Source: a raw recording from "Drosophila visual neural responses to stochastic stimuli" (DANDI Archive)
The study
The authors use two-photon microscopy to image neurons of the motion-detection circuit in the optic lobe of living fruit flies viewing visual stimuli. They alter ion channel expression in single cell types to ask how the timing of excitatory and inhibitory inputs sets the speed tuning of the direction-selective T4 and T5 cells.

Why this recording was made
It is one of many from several flies, including controls and flies with slowpoke RNAi in Tm3. This female overexpresses the potassium channel slowpoke in Tm3, an excitatory medulla input to T4. The single grey panel shows GCaMP6f in Tm3 (brighter when calcium rises; 930 nm excitation). The clip is an excerpt (raw frames 2535-3314 of 11577), 4 raw frames averaged per movie frame, about 0.31 s apart, 0 to 59.69 s, using the stated 13 Hz (the series header says 3 Hz, taken as an error). Averaging hides faster changes. Which stimulus was shown, and when, is not stored. Frames appear already motion-corrected, which can leave black margins or jumps; 1 px smoothing, fixed contrast, no bleaching correction. Horizontal stripes or uniform flicker are probably stray stimulus light. Scale and orientation unknown; no structures are labelled.

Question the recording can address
Does Tm3 fluorescence change over this minute, and if so where, when and how uniformly across the field?

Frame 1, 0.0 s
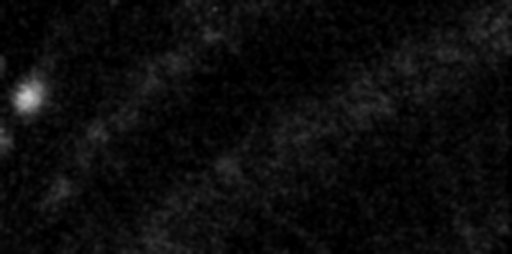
Tm3 neurons repeat column by column across the fly's medulla and carry brightness-increment (ON) signals to T4. In other work, light reduces glutamate release from L1, which relieves inhibition on Tm3. Tm3 then depolarizes, calcium enters, and its terminals in layers M9/M10 release acetylcholine onto T4 dendrites. T4 compares this fast excitation with delayed and inhibitory inputs from neighbouring columns, so Tm3's timing helps set the speed T4 prefers. Slowpoke is a calcium-activated potassium channel. Extra copies should repolarize Tm3 sooner and probably shorten its responses, although frames averaged over 0.31 s can hardly resolve that.

Here the Tm3 arbors rest at low GCaMP6f signal, forming two faint, roughly parallel bands, one narrow and beaded, the other broader and more diffuse. These are probably two of the medulla layers where Tm3 branches, and the beads may be individual columns. With no layer labelled, I can't say which band holds the T4-contacting terminals. The compact round body outside the narrow band is far brighter and may be a Tm3 soma in the cell-body rind, with another cut off at the edge. Its brightness could reflect indicator load as easily as high calcium. One frame gives a baseline, so whether any column is active depends on what changes next.

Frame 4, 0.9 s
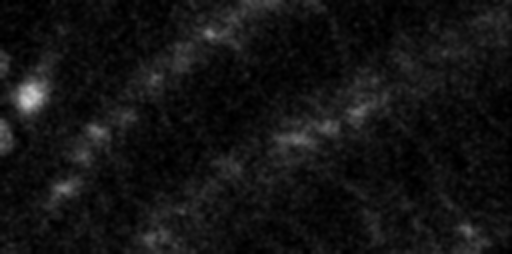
Tm3 calcium is rising in both arbor bands, but only in some columns. In the narrow band, beads at the end nearest the bright cell body strengthen first, by 0.6 s, and others farther along join by 0.9 s. In the broad band, one spot stirs at 0.6 s, then a short run of neighbouring patches lights together at 0.9 s while the rest stays dim. The gap between the bands stays dark, which argues against stray stimulus light.

The columns were probably depolarized by a local brightness increase, opening voltage-gated calcium channels in their arbors. The staggered onsets could mean an edge crossing neighbouring columns or patches of changing contrast, but three steps cannot show a direction. The bright cell body barely changes, as expected if calcium enters mainly in the neurites. The bodies at the edge come further into view, so a small tissue shift may contribute to the brightening.

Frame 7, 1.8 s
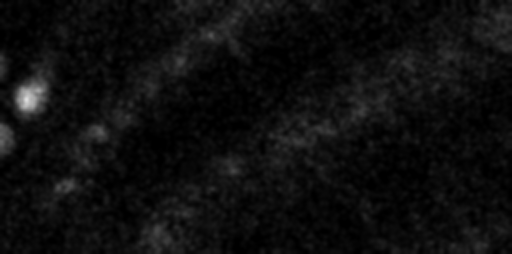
The Tm3 columns finish one calcium transient. Arbor GCaMP6f peaks around 1.2 s, when the narrow band's beads are brightest and the active patches of the broad band merge into a continuous run. Both bands then dim together through 1.5 s and are close to baseline by 1.8 s, as expected if they are two arbor levels of the same neurons. A faint thread leaving the narrow band at 1.5 s may be a Tm3 axon linking them.

Tm3 probably repolarized as its ON drive ended or adapted, closing calcium channels while pumps cleared the calcium. Extra slowpoke could hasten this, but GCaMP6f's own decay takes a few tenths of a second, and there is no control here.

The bright cell body stays steady, so the fall is confined to the arbors. The edge bodies slip partly out of view at the peak and return as the arbors dim, which weakens my earlier suggestion that a sideways shift caused the brightening.

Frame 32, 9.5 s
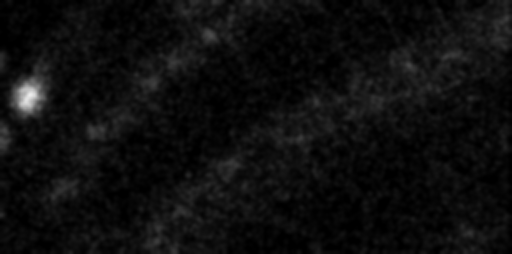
Tm3 calcium rises a second time before the columns settle. After the first transient both arbor bands dip and flicker upward at 3.1 s. The narrow band's beads near the cell body lift at 4.0–4.3 s, and at 4.6 s the middle of the broad band and the narrow band's far stretch brighten together. The broad band's middle comes close to its first peak, while the beads near the cell body regain only about a third of their earlier rise. Most of this signal is gone by 5.5 s, and the arbors reach their floor at about 6.5 s and stay faint and diffuse.

A renewed ON drive probably depolarized the same middle columns about 3.4 s after the first peak and reopened their calcium channels. Pumps then cleared the calcium once that drive ended. The bright cell body keeps its brightness, which argues against general bleaching.

That body shows a thin process from about 3.4 to 6.5 s, probably its primary neurite, supporting its identity as a neuronal soma. The neurite stays in view after the arbors have dimmed, so the focal drift that reveals it does not by itself explain the second rise.

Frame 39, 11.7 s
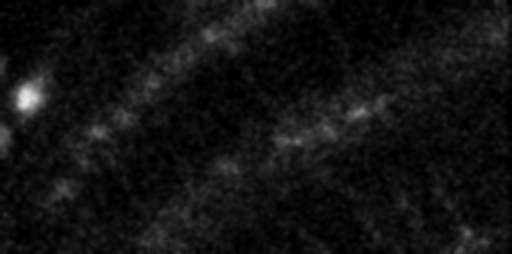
Tm3 columns are beginning another calcium rise after about five quiet seconds. Both arbor bands stay faint and diffuse through 10.8 s, with at most a slight lift at 11.1 s. At 11.4 s the narrow band's beads nearest the cell body and the middle of the broad band strengthen together. By 11.7 s the narrow band is brighter along most of its length, and three neighbouring patches stand out in the broad band while its two ends stay dim.

A new brightness increment in those columns' receptive fields probably reopened their calcium channels, and the nearly simultaneous rise fits two arbor levels of the same neurons. The narrow band again starts near the cell body, as in the first transient, but two steps cannot establish motion. The middle columns' renewed response argues against bleaching. The steady cell body and dark gap argue against stray light, although the arbors' sharper look leaves room for a small focus change.

Faint spots and threads also appear beyond the broad band, perhaps Tm3 axons heading for the lobula.

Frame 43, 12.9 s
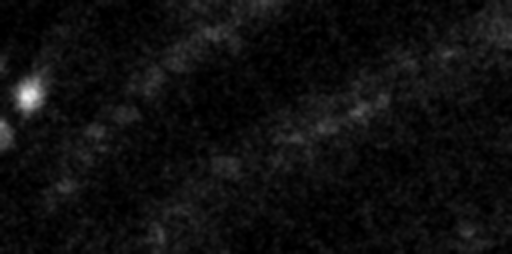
The Tm3 columns let this calcium rise fade slowly, after a peak at 11.7–12.0 s. The middle of the broad band brightens as much as it did in the first response, but both stretches of the narrow band stay well below theirs. The narrow band's beads nearest the cell body are already weaker at 12.0 s, while its farther stretch and the middle of the broad band hold their signal. Both bands then dim gradually, and by 12.9 s the middle columns of the broad band remain the most raised.

Tm3 probably repolarized as its ON drive waned, letting pumps clear calcium. The early start and early fade near the cell body would suit a stimulus reaching those columns first, but the lag is about one frame and small drift could mimic it. The lingering middle columns may receive longer drive or simply hold more indicator.

The threads beyond the broad band fade too, so they may carry calcium with the arbors or have left focus. The soma stays bright throughout.

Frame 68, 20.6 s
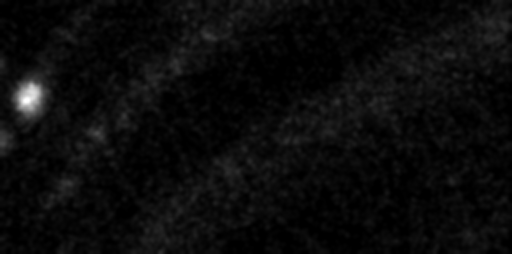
Tm3 columns keep a weak calcium signal for about two more seconds, then rest. The middle of the broad band does not fade steadily: it nears its floor at 13.8 s, lifts slightly from 14.2 s to a small peak at 15.1 s, and is back at rest by 16.0 s. The narrow band's far stretch lifts a little at 14.5–15.4 s as well. From then on the broad band is faint and nearly even along its length, and the narrow band keeps only a few weak beads.

The small late lift comes about 3.4 s after the peak, the same delay as the second rise at 4.6 s, so a weaker follow-up drive to the same columns is likelier than slow clearance alone. It is faint enough that this stays a guess. Once drive ended, calcium extrusion removed the differences between columns. More indicator in the middle columns would have kept them brighter at rest, so extra drive explains them better. The soma stays bright, arguing against bleaching.

The soma's thin process reappears around 17.5–19.7 s and fades by 20.6 s while the arbors stay quiet. Focal drift therefore occurs without arbor responses.

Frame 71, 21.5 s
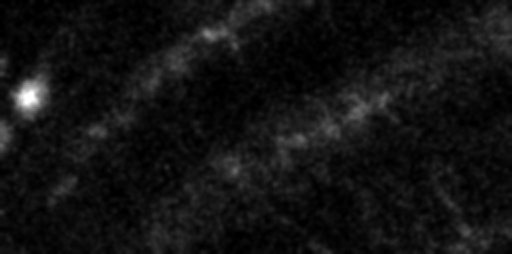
Tm3 columns are starting a new calcium response. From rest at 20.6 s, both arbor bands strengthen slightly at 20.9–21.2 s, then more steeply by 21.5 s, when the middle of the broad band resolves into a chain of bright patches while its ends stay dim. A new ON drive has probably depolarized these columns again and reopened their calcium channels. The same middle columns respond as before, so the quiet spell was not bleaching or lasting loss of responsiveness.

The narrow band now brightens most in its stretch far from the soma, with only modest beads near it. This weakens my idea that the stimulus reaches the columns near the soma first; the pattern may vary between presentations. Active spells have now begun near 0.6, 11.4 and 20.9 s, roughly 10 s apart, which hints at a repeating stimulus, though none is recorded.

The threads beyond the broad band reappear too, consistent with calcium in Tm3 axons. The soma and dark gap barely change, arguing against stray light, but the sharper arbors leave some room for refocusing.

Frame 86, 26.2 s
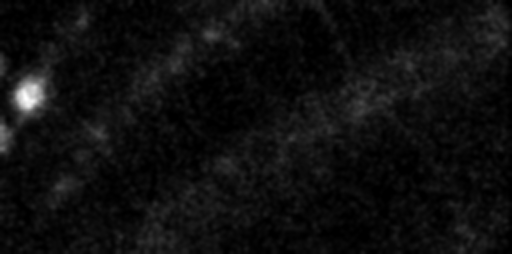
The Tm3 columns lose only about half of this calcium rise before a stronger one follows, about 3 s after the first began. The signal bottoms out around 22.8 s without reaching rest, then climbs from 23.4 s. The narrow band's beads near the soma peak at 24.0 s, its far stretch at 24.3–24.6 s. In the broad band the peak moves along the middle chain, from the patches nearer the soma's end at 24.3 s to those farther along at 24.9 s, which stay bright until 25.5 s while the nearer ones fade. Patches beyond the chain also lift. By 26.2 s both bands are faint.

A matching shift in two arbor levels suggests a brightness edge crossing neighbouring receptive fields and depolarizing columns in turn, which partly revives the idea I weakened at 21.5 s. Uneven local contrast could mimic it. A follow-up rise about 3 s after the first also occurred at 4.6 s, so the pair fits within a cycle of roughly 10 s.

A thin thread from the narrow band toward the broad one, probably an axon, remains faintly visible as the arbors dim. The soma also looks less sharp, so defocus may exaggerate the final fade.

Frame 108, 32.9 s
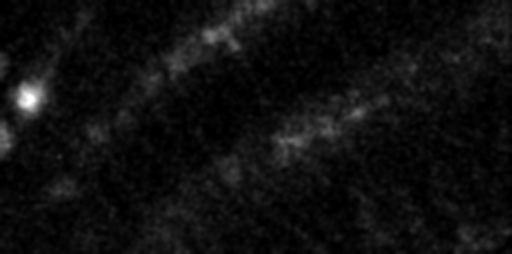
The Tm3 columns rest for about four seconds, then respond in two steps, the soma's end first. From 27.4 to 30.5 s both arbor bands stay faint and nearly even. The soma looks compact and bright again, so defocus no longer explains the last fade. At 30.8 s the narrow band's bead nearest the soma's end of the array strengthens, and by 31.1–31.4 s the beads there are among the brightest they have been, with the broad band's end on the same side also lit. The rest of both bands lifts only modestly. These beads fade by 32.3 s, as the middle of the broad band flickers up at 32.0 s. At 32.9 s that middle lights into a run of patches and the narrow band brightens strongly in its far stretch, including a small side branch.

A local ON drive probably reached the columns near the soma first and the farther ones 1.5 s later, the order seen at 24.0–25.2 s. That fits patchy or moving contrast better than uniform light. The soma does not brighten and the gap stays dark, arguing against stray light. Faint threads beyond the broad band return too, probably Tm3 axons, though the sharper arbors again allow a small focus contribution.

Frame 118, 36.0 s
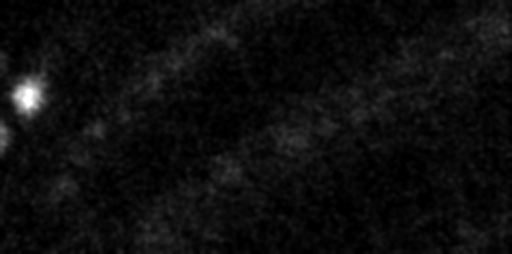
The Tm3 columns end one calcium response and fire another about two seconds later. By 33.8 s the middle of the broad band has lost most of its rise and the far stretch of the narrow band keeps about a third. Both climb again at 34.2–34.5 s and peak at 34.8 s, when the broad band's middle is as bright as at 32.9 s and the narrow band's far stretch regains about three quarters of its rise. The signal falls away from 35.1 s and both bands are faint by 36.0 s.

A second ON drive to the same columns has probably reopened their calcium channels, and pumps cleared the calcium as it waned. Follow-up rises also occurred at 4.6 and 24 s, so a pair of drives within each active spell is becoming likely.

The narrow band's beads near the soma, already spent after 31.4 s, stay weak and nearly steady throughout. The rise and fall are therefore confined to the columns that respond, which fits calcium better than general dimming or refocusing. The soma stays bright, although its thin process fades, so some focal drift continues.

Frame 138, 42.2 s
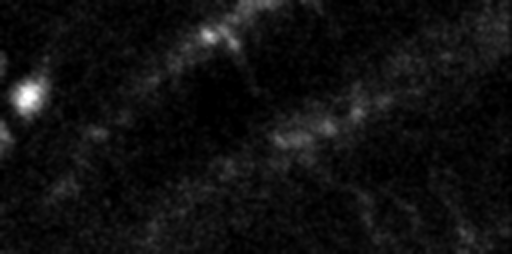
The Tm3 columns rest for nearly five seconds and then fire another calcium response. Both arbor bands stay faint and nearly even from 36.3 to 40.6 s. The middle of the broad band and the far stretch of the narrow band lift briefly at 40.9 s, sink again by 41.5 s, and rise from 41.8 s, when the soma's end lifts slightly too. By 42.2 s the middle of the broad band is a chain of bright patches, and the narrow band's far stretch is brighter than at any earlier moment. A side branch there continues as a thin thread toward the broad band, probably a Tm3 axon carrying the depolarization between arbor levels.

The beads near the soma stay weak at the peak, so a local ON drive probably reached much the same columns as at 32.9 s. Active spells have now begun near 0.6, 11.4, 20.9, 30.8 and 40.9 s, about 10 s apart, which supports a repeating stimulus.

The soma's process lengthens at 39.1 s while the arbors stay quiet, so that drift alone does not light them. The crisper threads beyond the broad band still allow some refocusing at 42.2 s.

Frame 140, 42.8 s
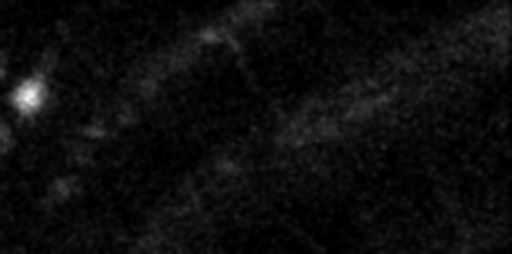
The Tm3 columns lose most of this calcium response within about 0.6 s, faster than they did after 32.9 s. The far stretch of the narrow band and the middle of the broad band dim together through 42.5 s. By 42.8 s only a weak bead and a diffuse streak remain. Tm3 probably repolarized as its ON drive waned, closing calcium channels while pumps cleared the calcium. Extra slowpoke could hasten that, but GCaMP6f decay and 0.31 s averaging limit what this fall can show, and there is no control here.

The thread from the narrow band's side branch can be followed almost to the broad band at 42.5 s, strengthening the case for an axon joining two arbor levels of one Tm3 cell.

The beads near the soma, which barely joined the response, keep their signal, so the loss again follows activity rather than general dimming. The threads beyond the broad band fade and its patches blur, so a small focus change may exaggerate the drop.

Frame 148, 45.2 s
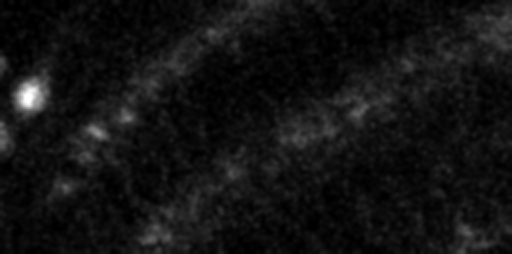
The Tm3 columns hold a low, fluctuating calcium signal for about two seconds, then start a stronger rise at 45.2 s, 3 s after the last peak. The middle of the broad band and the far stretch of the narrow band flicker between rest and a modest lift from 43.1 to 44.9 s, so weak drive probably persists. At 44.9 s the broad band's outermost end lifts alone. The narrow band's beads near the soma then brighten most, along with the broad band's patches toward the same end and, more modestly, its middle. The far stretch of the narrow band, which dominated the 42.2 s response, gains little.

A new ON drive has probably reached columns that the previous one mostly missed. This again places a follow-up rise about 3 s after a response, as at 4.6 and 24 s, so such pairs may be part of each roughly 10 s cycle. The early lift at the opposite end suggests that more than one region is driven.

The soma stays steady and the gap dark, arguing against stray light. The rise near the soma spans only one frame so far and the beads also look crisper, so refocusing may contribute.

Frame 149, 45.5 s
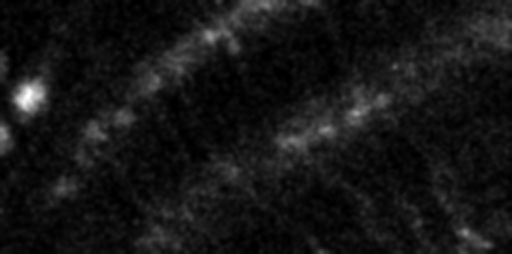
The new calcium response moves along the Tm3 array, from columns near the soma to those farther along. Between 45.2 and 45.5 s, the narrow band's beads nearest the soma dim while its far stretch and side branch brighten. The broad band shifts the same way: patches toward the soma's end fade as its middle sharpens into a bright chain.

The matched shift suggests that a brightness edge depolarized successive columns, opening calcium channels in the newly reached cells as the first ones repolarized. It repeats the order seen at 24.0–25.2 s and from 31.1 to 32.9 s, though this handover takes one frame rather than about a second. The broad band's outermost end, lit since 44.9 s, does not fit a single edge crossing the whole field. This drive also engages the far columns that responded at 42.2 s, only later.

Threads beyond the broad band reappear, probably Tm3 axons carrying calcium. Their crispness, and a bead fade that is quick for GCaMP6f, leave room for a tilt or focus change, although the soma stays bright and the gap dark.

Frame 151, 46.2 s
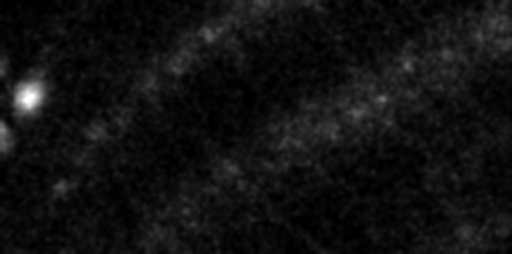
The calcium response leaves the central Tm3 columns and continues toward the outer ones. The narrow band and its side branch are already weaker at 45.8 s, while the middle of the broad band still holds a bright patch on its far side. By 46.2 s that chain has broken down into a diffuse streak with a few small spots, yet patches between it and the broad band's outer end keep strengthening. Tm3 probably repolarized in the central columns as its ON drive passed, closing calcium channels while pumps cleared the calcium, and the drive reached farther columns.

Within the chain, the patches on the soma's side dim first and the farthest last, the order in which they were reached. Together with the late outer columns, this strengthens the reading of an edge moving away from the soma's end. The beads near the soma, which stayed steady as the 42.2 s response faded, now dim too, consistent with their having taken part this time.

The threads beyond the broad band fade and the arbors blur, so a focus or tilt change may exaggerate the central drop. Uniform defocus would not raise the outer patches.

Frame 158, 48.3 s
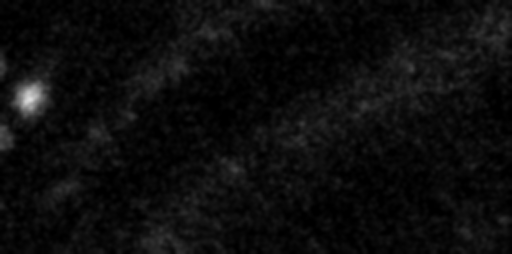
The Tm3 columns sink back to rest, the outer ones last. The middle of the broad band loses most of its leftover signal by 46.5 s, but patches farther along hold theirs until about 47.1 s before fading, and the band is faint and nearly even at 48.3 s. The narrow band's far stretch weakens too, and its beads near the soma flicker but end slightly dimmer. ON drive probably lingered in the outer columns after leaving the central ones, then ended, so calcium channels stay shut while pumps clear the last calcium.

The response therefore travelled from the soma's end at 45.2 s through the middle at 45.5–45.8 s to the outer patches at 46.2–47.1 s. The same order in neighbouring columns suits a moving edge better than a flash. The central tail is longer than GCaMP6f's usual decay, so it may reflect weak residual drive or slow calcium clearance rather than the indicator alone.

The soma also ends a little dimmer and less sharply peaked. A small focus drift therefore probably accounts for part of the late fading.

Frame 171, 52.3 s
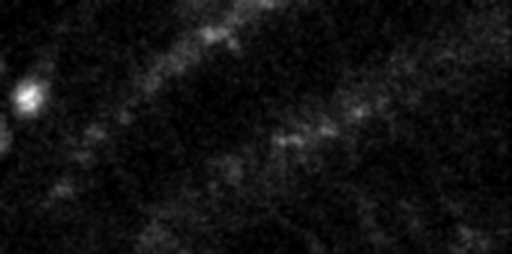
The Tm3 columns rest until about 50.5 s, then build a new calcium response in steps. At 50.8–51.1 s the narrow band lifts along most of its length, including the beads near the soma, and the middle of the broad band strengthens diffusely. The beads near the soma then fall back and the middle holds a modest signal for about a second. Between 52.0 and 52.3 s the narrow band's far stretch and side branch brighten sharply, and the broad band's middle resolves into a chain of bright patches. A weak ON drive has probably been followed by a stronger one to the same central columns.

A modest lift about a second before the main peak also preceded the 42.2 s response. This spell begins roughly 10 s after the one at 40.9 s, supporting a repeating stimulus. Earlier spells brought a second rise of varying size about 2 to 3 s after the first, so one may follow here.

The soma stays bright and the gap dark. However, the broad band's end farthest from the soma dims slightly and threads sharpen beyond the band, so a small tilt or focus change probably adds to the contrast.

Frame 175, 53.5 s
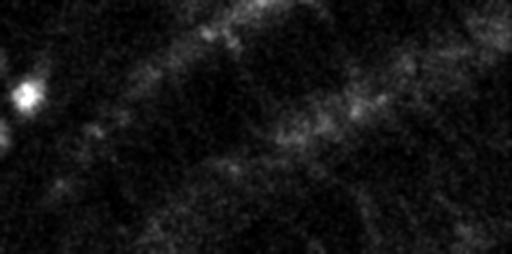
This Tm3 response outlasts those at 32.9, 42.2 and 45.5 s, and its calcium signal spreads toward the columns farthest from the soma. The middle of the broad band holds its chain of patches through 52.6 s, then softens at 52.9–53.2 s as the narrow band dips too. Patches in the broad band's previously dim far end strengthen from 53.2 s. By 53.5 s the middle chain recovers, strongest on its far side, and the narrow band's far stretch brightens again, while its beads near the soma fade slightly.

ON drive has probably moved on to those outer columns, opening their calcium channels, with a renewed input to the middle ones. Outer patches also joined the responses at 24 and 46 s, so these columns respond repeatedly.

The far end had dimmed as the tissue apparently tilted by 52.3 s, and the soma now looks more compact and brighter. Returning focus could therefore explain part of this apparent spread.

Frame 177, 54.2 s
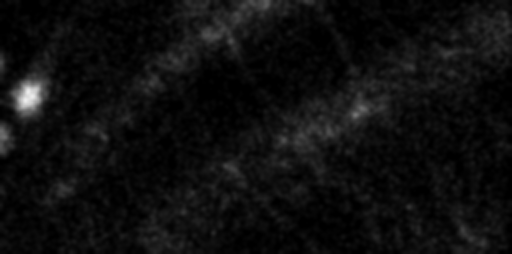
The Tm3 columns reach a second peak at 53.8 s and then begin to let it go. At 53.8 s the broad band's far end has already dimmed, but the middle of the broad band is brighter than at 52.6 s and the narrow band's far stretch and side branch still hold their signal. By 54.2 s all of these have dropped. The middle chain breaks down from the soma's side first into a diffuse streak around one persistent patch on its far side. ON drive has probably waned, so Tm3 repolarizes and pumps clear calcium.

This second peak comes about 1.5 s after the first, sooner than the 2 to 3 s follow-ups of earlier spells, so the two may be one drive with a brief lull. The patch farthest along again dims last, as at 46.2 s. The far-end brightening lasted only two or three frames, which leaves room for a flicker of focus alongside a brief drive.

The soma is slightly dimmer at 54.2 s, and a thin thread, probably an axon, leaves the narrow band's side branch as the arbors blur. A focal shift therefore probably exaggerates the fall.

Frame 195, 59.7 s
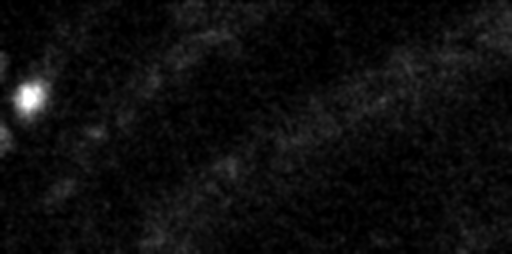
The Tm3 columns return to rest after an uneven tail and stay there, with no further full response before the clip ends. The middle of the broad band does not decay smoothly: with the narrow band's far stretch it flickers slightly upward at 54.8–55.1 s and again at 55.7 s, then fades from 56.0 s and is faint and nearly even by 56.6 s. Weak ON drive has probably lingered for two seconds before ending, leaving pumps to clear the residual calcium. The lift at 55.7 s comes about 3.4 s after the 52.3 s rise, like the faint follow-up at 15.1 s, but it is too small to call a separate response.

The soma ends brighter while the arbors are dim, which argues against bleaching and fits focal drift better than somatic activity.

Across the minute, Tm3 calcium rose in six active spells of about five seconds, roughly 10 s apart, with about five quiet seconds between them. The central columns and the narrow band's far stretch joined most often, and columns near the soma joined strongly near 1, 24, 31 and 45 s. Without a control in this recording, none of this isolates slowpoke's effect.

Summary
Tm3 neurons carry brightness-increment signals from the outer medulla to T4. From other work, light relieves glutamatergic inhibition from L1, Tm3 depolarizes, calcium enters and its outputs in M9/M10 drive T4 (PMC6845231, PMC8891015). Here, GCaMP6f in two arbor bands, probably two medulla layers joined by visible axons, rose in six active spells of about five seconds. They began near 0.6, 11.4, 20.9, 30.8, 40.9 and 50.8 s, with about five quiet seconds between. Within spells, peaks came near 1.2 and 4.6, 11.7, 21.5 and 24.6, 31.4, 32.9 and 34.8, 42.2 and 45.5, and 52.3–52.6 and 53.8 s, with faint late lifts at 15.1 and 55.7 s. Both bands usually rose and fell together, as expected of two arbor levels of the same cells. Central columns of the broad band and the narrow band's far stretch responded most often; columns near the soma joined strongly near 1, 24, 31 and 45 s. Between spells the bands were faint and nearly even, probably because local ON drive had ended and pumps had cleared calcium.

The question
Yes, Tm3 fluorescence changes, repeatedly and unevenly. The broad band's middle more than doubled over rest at most peaks, and the gap between bands changed little. At 31.1–31.4 s the soma's end of both bands was bright while the middle was only modestly raised; at 42.2 s the reverse held. Dark gap, selective columns and repeated recovery argue against stray light and bleaching. The soma's process drifted in and out of focus without tracking the arbor signal, so drift is a contributor rather than the cause. Spells about 10 s apart also occur in a control fly and a slowpoke-RNAi fly of the same set, which points to the stimulus, not to slowpoke. A second overexpressing fly shows this rhythm less clearly. Without stimulus times and matched animals, slowpoke's effect cannot be judged.

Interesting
1. Activity shifted from the soma's end to farther columns at 24.0–25.2 s, from 31.1 to 32.9 s, and from 45.2 to 46.5 s, when it reached patches beyond the middle. A moving edge could be recruiting successive columns, although the broad band's outermost end lit early at 44.9 s. Confidence is good for the shift and low to moderate for motion. Single-column traces at full frame rate, aligned to stimulus records and a structural red marker, would test this.

2. Most active spells held a second rise about 2 to 3 s after the first, large at 24.6 and 45.5 s, medium at 4.6 and 34.8 s, faint at 15.1 s. A two-part stimulus or a cellular rebound could explain it; confidence is good for the pattern, low for the cause. Stimulus records, or single flashes on mapped receptive fields in slowpoke-overexpressing and control flies, would separate these.

3. The bright soma showed no matching transients, only slow drift, while one body cut off at the edge brightened by about a third when the arbors were active. Somatic calcium may differ between cells, but the bright soma is partly clipped by the display and the edge body moves in and out of view. Confidence is low. Sparse labelling of one Tm3 cell, imaged at soma and arbors together, would decide.

